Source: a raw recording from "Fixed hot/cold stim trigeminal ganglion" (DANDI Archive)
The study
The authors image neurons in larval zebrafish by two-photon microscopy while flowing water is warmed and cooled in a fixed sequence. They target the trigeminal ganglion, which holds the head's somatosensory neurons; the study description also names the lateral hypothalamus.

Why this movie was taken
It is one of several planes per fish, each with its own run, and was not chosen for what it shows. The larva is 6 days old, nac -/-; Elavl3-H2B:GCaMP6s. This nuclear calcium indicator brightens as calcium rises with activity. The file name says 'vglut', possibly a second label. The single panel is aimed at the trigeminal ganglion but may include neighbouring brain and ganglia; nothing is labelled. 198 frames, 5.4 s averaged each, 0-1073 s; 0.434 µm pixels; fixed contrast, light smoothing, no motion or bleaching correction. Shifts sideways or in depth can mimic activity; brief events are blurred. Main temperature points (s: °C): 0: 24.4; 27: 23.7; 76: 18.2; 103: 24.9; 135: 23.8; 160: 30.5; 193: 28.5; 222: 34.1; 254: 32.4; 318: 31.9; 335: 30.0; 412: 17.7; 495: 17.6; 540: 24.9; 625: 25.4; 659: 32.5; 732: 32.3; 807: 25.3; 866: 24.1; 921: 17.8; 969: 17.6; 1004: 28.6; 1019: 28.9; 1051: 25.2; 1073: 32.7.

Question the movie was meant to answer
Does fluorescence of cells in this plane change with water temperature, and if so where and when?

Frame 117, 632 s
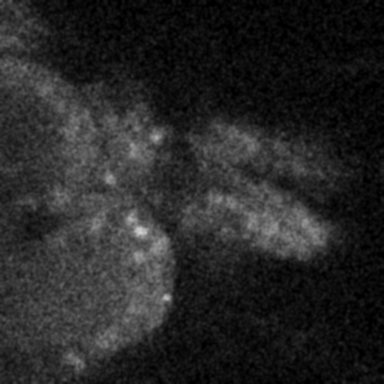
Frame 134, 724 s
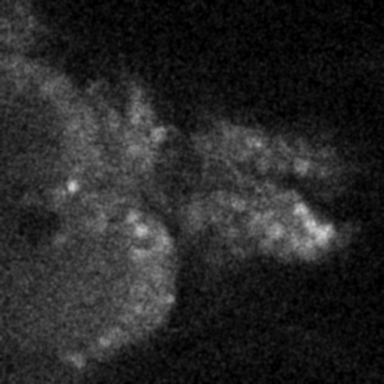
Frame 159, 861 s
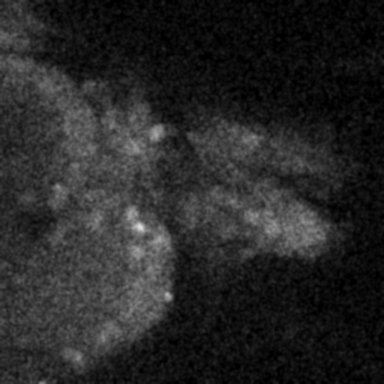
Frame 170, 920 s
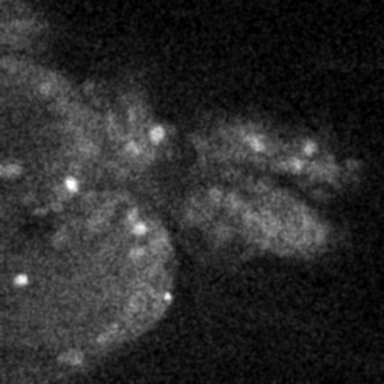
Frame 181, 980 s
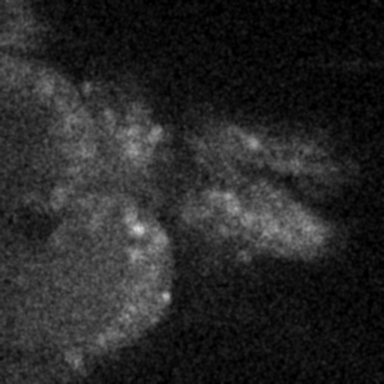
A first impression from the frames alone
A brain neuron reports 25 °C only when it is reached from cold (history-dependent response). Frames: it saturates late in rewarming (103 s, 534-545 s, 1013-1024 s) and stays lit for about 40-100 s. It is dark at 24.4 °C at the start and near 25 °C after heat (822-861 s). The same temperature therefore gives opposite states depending on the preceding one. A moderate response also appears at 648-686 s on heating from 25 °C, so recovery from cold is not its only trigger. Inference: rebound from cold-driven inhibition, an integrated warming signal, or a comparison with a slowly updated set point. The summary reports a similarly placed cell in two nearby planes of this fish.

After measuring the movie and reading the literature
Brain cell's 25 °C response depends on history
In one larval zebrafish, a single brain cell was bright at about 25 °C after the water had been cold and dark at about 25 °C after it had been hot, in all three recordings that showed it, but the cause of this dependence on recent temperature could not be settled.

A cell at the edge of the brain, beside the cranial ganglia, gave different answers to about the same water temperature. In one fish and three separate runs it was bright on 6 of 6 plateaus at 25 °C after cold, and dark in 3 of 3 visits to 24-25.5 °C after heat. That the three planes show one cell is inferred from its position. The after-heat test was given only once per run.

The first reader's wording is too sharp. Near 1051 s the cell is bright at 25.2 °C reached by cooling from 28.9 °C, in all three runs. On the last, fast rewarming it is still dark at 24.5 °C and lights at 26.7-28.8 °C. It responds weakly to heating from 25 to 32 °C, and how long it stays lit at constant 25 °C differs: plane 1 remains near maximum when the others have faded. The supported claim is dependence on recent history, not a 25 °C detector.

Depth movement is the main hazard, and it is real: brightness correlates with anatomical shift (r 0.55-0.78). Three controls argue against it as the cause. Plane 1 reaches the same depth in heat and the cell is dark. Main has 19 dark frames matching the bright anatomy. Bright plane 2 frames resemble resting plane 1, where the cell is dark after heat. But in main only one after-heat frame is depth matched, and in planes 1 and 2 none, so a small chance remains, and amplitudes may be affected. Averaging and clipping distort timing and peaks, but cannot create the opposite states.

The mechanism is not settled. Absolute temperature fails on held-out cycles (R2 0.02). Temperature plus difference from a slow average reaches 0.74 and beats shifted nulls in each plane, which first led me to a slow set point. A further test went against that: time since cold, alone, reaches 0.85, and a 30-60 s slope 0.72. An after-effect of cold is now my preferred reading, at about one in two; the weaker response to heating long after cold argues against it as the only trigger. The single fixed stimulus sequence cannot separate these accounts. Blocking inhibition, varied cold and recorded swimming are needed.

Two other fish, one unmatched plane each, showed no match. The claim therefore covers one cell in one fish; one neighbour in plane 2 is only similar.

The nearest paper opened, PMC10310322, already reports slow heating, slow cooling and rate-coding neurons in larval zebrafish. What is left as new is history dependence over tens of seconds to minutes at a matched mild temperature. I judge it a new case of a known kind.

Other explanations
1. Comparison with a temperature averaged over about 40-180 s (or a warming signal smoothed over 30-60 s), limited in heat: about 0.3. For: held-out R2 0.72-0.74; explains 645-690 s and the dark start. Against: time since cold does better on the mean trace; does not explain the fade at 605-625 s (difference still +1.9 °C).
2. Latch set by warming past about 24 °C after cold, reset by heat or a 100 s timeout: about 0.08. r2 0.85 but in-sample; cannot produce 645-690 s.
3. Depth shift: about 0.06. Against me: shifts are real and track rewarming; brightness correlates with similarity to the bright-period anatomy (r 0.55, 0.76, 0.78 in planes 0, 1, 2), and in planes 1 and 2 no after-heat 25 °C frame is at the depth of the bright frames. For neural activity: in plane 1 the same depth is reached in heat at 223-245 and 669-686 s with the cell dark (similarity 0.78-0.80, activity 0.04-0.09); in main 19 of 133 dark frames match the bright anatomy, including 615-637 s at 25 °C, but only one after heat (866 s); bright plane 2 frames resemble plane 1 at rest after heat (0.79; bright-to-bright 0.86), where the cell is dark. Depth may still shape amplitudes and duration.
4. Swimming or arousal tied to rewarming: about 0.06; behaviour absent from the record.

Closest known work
NEAREST, opened: PMC10310322 (eLife 2023): larval zebrafish, nuclear calcium sensor, heat stimuli. Reports neurons responsive to slow heating or slow cooling (clusters 1 and 4, forebrain), rate of heating (cluster 3, hindbrain), cold (cluster 12), and warns that its 10 s history may be too short. Same: temperature coded relative to the past, nonlinear classes. Left as new: dependence on cold or heat over tens of seconds to minutes at matched 25 °C, in one cell.
Also opened, passages only: PMC12151342 (reuses those models, no matching cell seen); PMC10624821 (fly second-order neurons, brief responses to rate of change in either direction); PMC10611468 (review, nothing matching seen). Not opened: PMC9635662 (abstract; worm AFD circuit combines past and present temperature).

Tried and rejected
Absolute temperature and short slope: fail on held-out cycles. 'Rising versus falling': fails at 1051 s. 'Slow set point' as the preferred cause: withdrawn after the time-since-cold test. Depth artefact as sole cause: unlikely, not fully excluded for the after-heat state. Profile search: r 0.89-0.96 at the cell in planes 0-2 (positive control); plane 5 and fish 81 gave weaker hits (r up to 0.74 and 0.67) that I take as depth drift, and fish 45 none. Fish 81's similarly placed cell is cold-driven (r with temperature -0.80). First registration call failed on an argument and was rerun.
RAW DATA PROCESSING: averaging 13 raw frames (5.4 s) and smoothing blur timing but cannot create opposite states lasting tens of seconds; fixed contrast clips peaks and flattens plateaus; the whole run was used, no projection or selected excerpt; no depth correction is possible from a single plane.

